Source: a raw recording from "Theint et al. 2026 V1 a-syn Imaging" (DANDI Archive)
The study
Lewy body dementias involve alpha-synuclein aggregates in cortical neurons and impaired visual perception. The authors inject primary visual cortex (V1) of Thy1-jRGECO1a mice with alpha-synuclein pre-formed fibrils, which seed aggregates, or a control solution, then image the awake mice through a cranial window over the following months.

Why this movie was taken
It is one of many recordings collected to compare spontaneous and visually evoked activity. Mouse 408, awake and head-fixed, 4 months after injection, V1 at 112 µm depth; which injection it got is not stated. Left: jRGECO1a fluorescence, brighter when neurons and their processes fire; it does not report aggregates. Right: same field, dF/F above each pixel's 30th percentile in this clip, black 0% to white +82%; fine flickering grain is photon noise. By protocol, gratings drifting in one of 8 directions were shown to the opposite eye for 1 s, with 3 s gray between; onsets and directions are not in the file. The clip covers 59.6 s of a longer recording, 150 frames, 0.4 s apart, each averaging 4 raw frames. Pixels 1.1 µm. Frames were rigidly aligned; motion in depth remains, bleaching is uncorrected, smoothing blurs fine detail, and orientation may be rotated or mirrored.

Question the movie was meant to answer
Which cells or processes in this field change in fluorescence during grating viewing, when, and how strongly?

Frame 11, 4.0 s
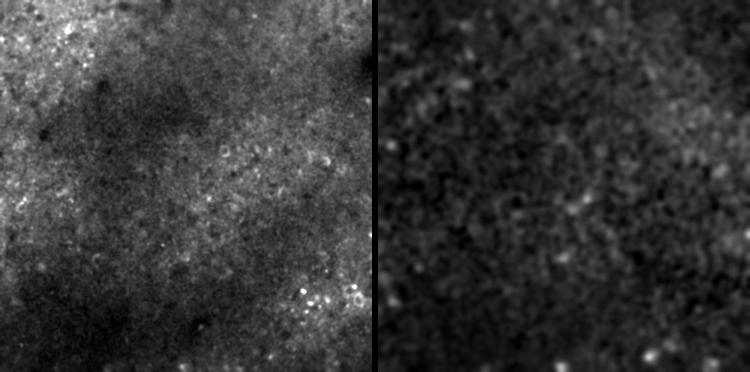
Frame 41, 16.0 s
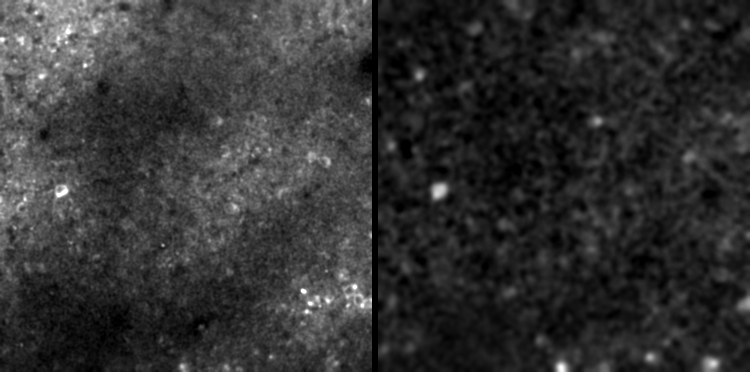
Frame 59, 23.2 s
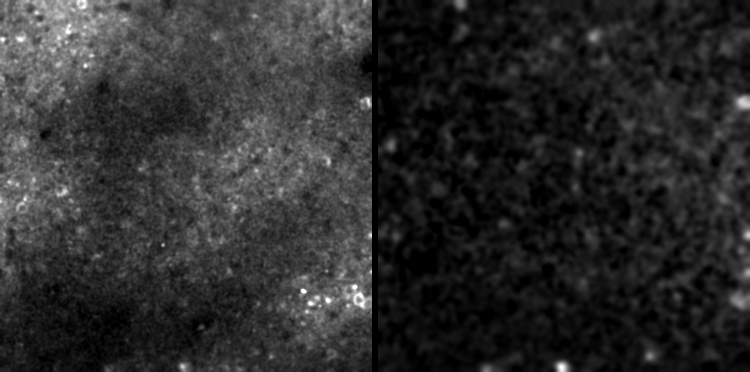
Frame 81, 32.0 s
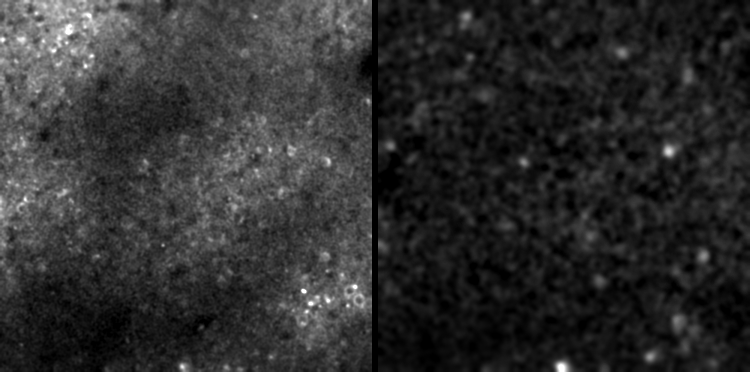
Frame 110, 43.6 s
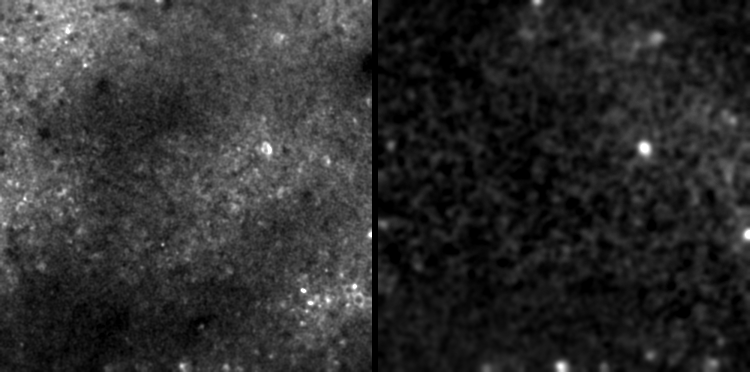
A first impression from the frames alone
Wave responses may repeat after 32 s, i.e. eight 4 s cycles, as a fixed order of eight directions would produce. Seen: this margin spot is bright at 4.0, 11.6, 23.6, 35.6, 43.6 and 55.6 s and absent or weak at 16.0 and 32.0 s. These times form three pairs about 32 s apart (4/36, 11.6/43.6, 23.6/55.6). In the gap-side kymograph the stronger waves include 3.6, 15.6, 35.6 and 47.6 s, also two 32 s pairs. The neuron active at 19.2-20.0 s is active again at 52.0 s. Known: eight directions at one trial per 4 s make a 32 s sequence if the order is fixed. Inference: wave-to-wave differences could carry direction tuning even though stimulus labels are missing. Against it: the 43.6 s neuron was silent at 11.6 s, the 16.0 s neuron repeated after 12 s, the 52.0 s event may include motion, the spot also appears at 59.6 s without a clear partner at 27.2 s, the spot is cut by the margin, and the clip holds less than two sequences. The contact sheets omit several wave peaks.

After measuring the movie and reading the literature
Visual cortex activity patterns repeat every eight gratings
In this mouse's visual cortex, a minority of cells and processes repeat their cycle-by-cycle brightness after 32 seconds, as expected if eight grating directions were shown in one repeating order; a second mouse shows this clearly, but two further grating recordings do not establish it.

Two limits come first. No stimulus log exists here, so the link to direction cannot be tested, and the clip holds less than two passes of eight.

V1 neurons prefer particular grating directions. If eight directions are shown one per 4 s in a fixed order, a tuned cell should fire at the same place in every 32 s pass. The first reader suspected this from a few structures.

The field brightens every 4 s. The margin spot's size repeats at eight cycles (r=0.91, six pairs), and the neuron between centre and gap fires at 0/32 and 19.6/51.6 s (r=0.96). Three of five named structures repeat; the 43.6 and 16.0 s cells do not.

I then ran the proposed test. Similarity between cycles over 150 spots is 0.27 at lag 8 and at most 0.08 at other lags from 1 to 11; 0 of 5,000 shuffles reach it. It survives in each half of the field, on a blind grid and after regressing motion and global brightness. All six lag-8 pairs are positive, and 24 of 150 spots repeat strongly, against 3-7 at lags 3-7. It is a minority: without the 50 best spots the peak is gone, although that selection is biased against it.

Other movies narrow the claim. Without choosing a window, lag 8 stands out in this movie (p=0.001) and mouse 342 (p=0.02, 27 of 150 spots), but not in 627 (p=0.23) or the shallower plane of mouse 408 (p=0.29, 7 of 150 spots). Neither of two spontaneous movies is significant, but their contrasts resemble those of the two weak grating movies.

Could processing make it? Averaging four frames, smoothing and a fixed contrast act alike on every cycle and cannot create an eight-cycle period. Per-pixel baseline and bleaching affect slow trends; detrending does raise similarity near 30-36 s, as the spontaneous movies show, but broadly, whereas here lags 7 and 9 are negative. Cropping to 60 s limits the count. Residual jumps are frequent after 42 s, and depth motion is untested.

The best explanation is a repeated eight-direction order seen through tuned cells (90% here). Removing main components abolishes the peak, as it does in simulated tuned data.

The biology is known: eight-direction tuning in Thy1-jRGECO1a V1 was published with labels (PMC6181368). What is left is practical: in some unlabelled clips, cycles can be sorted by sequence position, and a repeating order would mix direction with predictability, which can alter V1 gain (PMC9981605). The source paper was unreadable and may state the order. The full 1500-frame recordings would settle it.

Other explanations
1. Chance or picking pairs by eye: enough for the spot alone, not for the field test (0 of 5,000; p=0.001 without window choice). About 3%.

2. Slow drift and detrending: real. A plain shuffle also calls the spontaneous movies significant, and detrending pushes similarity up at 30-36 s. It makes a broad hump; here lags 7 and 9 are negative. It may explain 408/56 µm and 627. About 3% for this movie.

3. Brain motion: in-plane residual at most 0.45 px, but many jumps after 42 s. Regression leaves lag 8 at 0.26. Depth motion is untested; a focus proxy correlates -0.83 with brightness, at least partly because it is divided by brightness. About 3%.

4. Screen light leak: brightening is larger in brighter tissue up to mid levels (16 to 38 units) but not proportional in the brightest tenth; a small leak is possible. Spatial high-pass removes uniform light, and leak cannot select spots. Below 1%.

5. Randomised order that repeated by accident: very unlikely for a full block; a fixed random seed equals a fixed order.

6. Endogenous 32 s rhythm: not significant in the same mouse's spontaneous movie, though lag 8 ranks first there, and that was two months later. About 1%.

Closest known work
Nearest, opened in passages: PMC6181368, Thy1-jRGECO1a V1 cells with tuned responses to gratings in eight directions. Same indicator strategy and stimulus type; differs in anaesthesia, labelled stimuli and averaging over known trials. Left as new: only that the repeating order can be read from an unlabelled clip.

PMC5519560 (opened in passages): L2/3 neuropil responds to gratings more reliably than cells; two directions, pseudo-random order.

PMC9981605 (opened in passages): unexpected gratings in otherwise rotating sequences raise orientation gain in mouse V1 compared with random ones; bears on the risk of a predictable order.

Not opened, listing only: PMC11015011 (unsupervised V1 ensembles); PMC10849505 (multi-day sequence learning).

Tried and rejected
Neuropil wave amplitude as carrier: other lags are as large. Plain shuffle of cycles: too lenient, spontaneous movies pass it; replaced by the neighbour-lag contrast. Choosing the window by response: dropped as main evidence for 408/56 µm and 342, since those windows followed the lag structure; the 18 of 26 count is therefore not relied on. Claim of a repeat in all four grating movies: withdrawn after the window-free test. Sharpness of the frame-by-frame comb: 32 s is the highest tooth in all four grating movies after cubic detrending but only narrowly in 408/56 µm (0.090 against 0.088 at 48 s) and 627 (0.136 against 0.129 at 28 s), and by sharpness it is not the top lag in this movie, 408/56 µm or 627. Opposite-direction signature at lag 4: absent, -0.098. Shared order between movies: no consistent shift. Whole-field 4 s power is weak in 408/56 µm (2%) and 627 (13%).

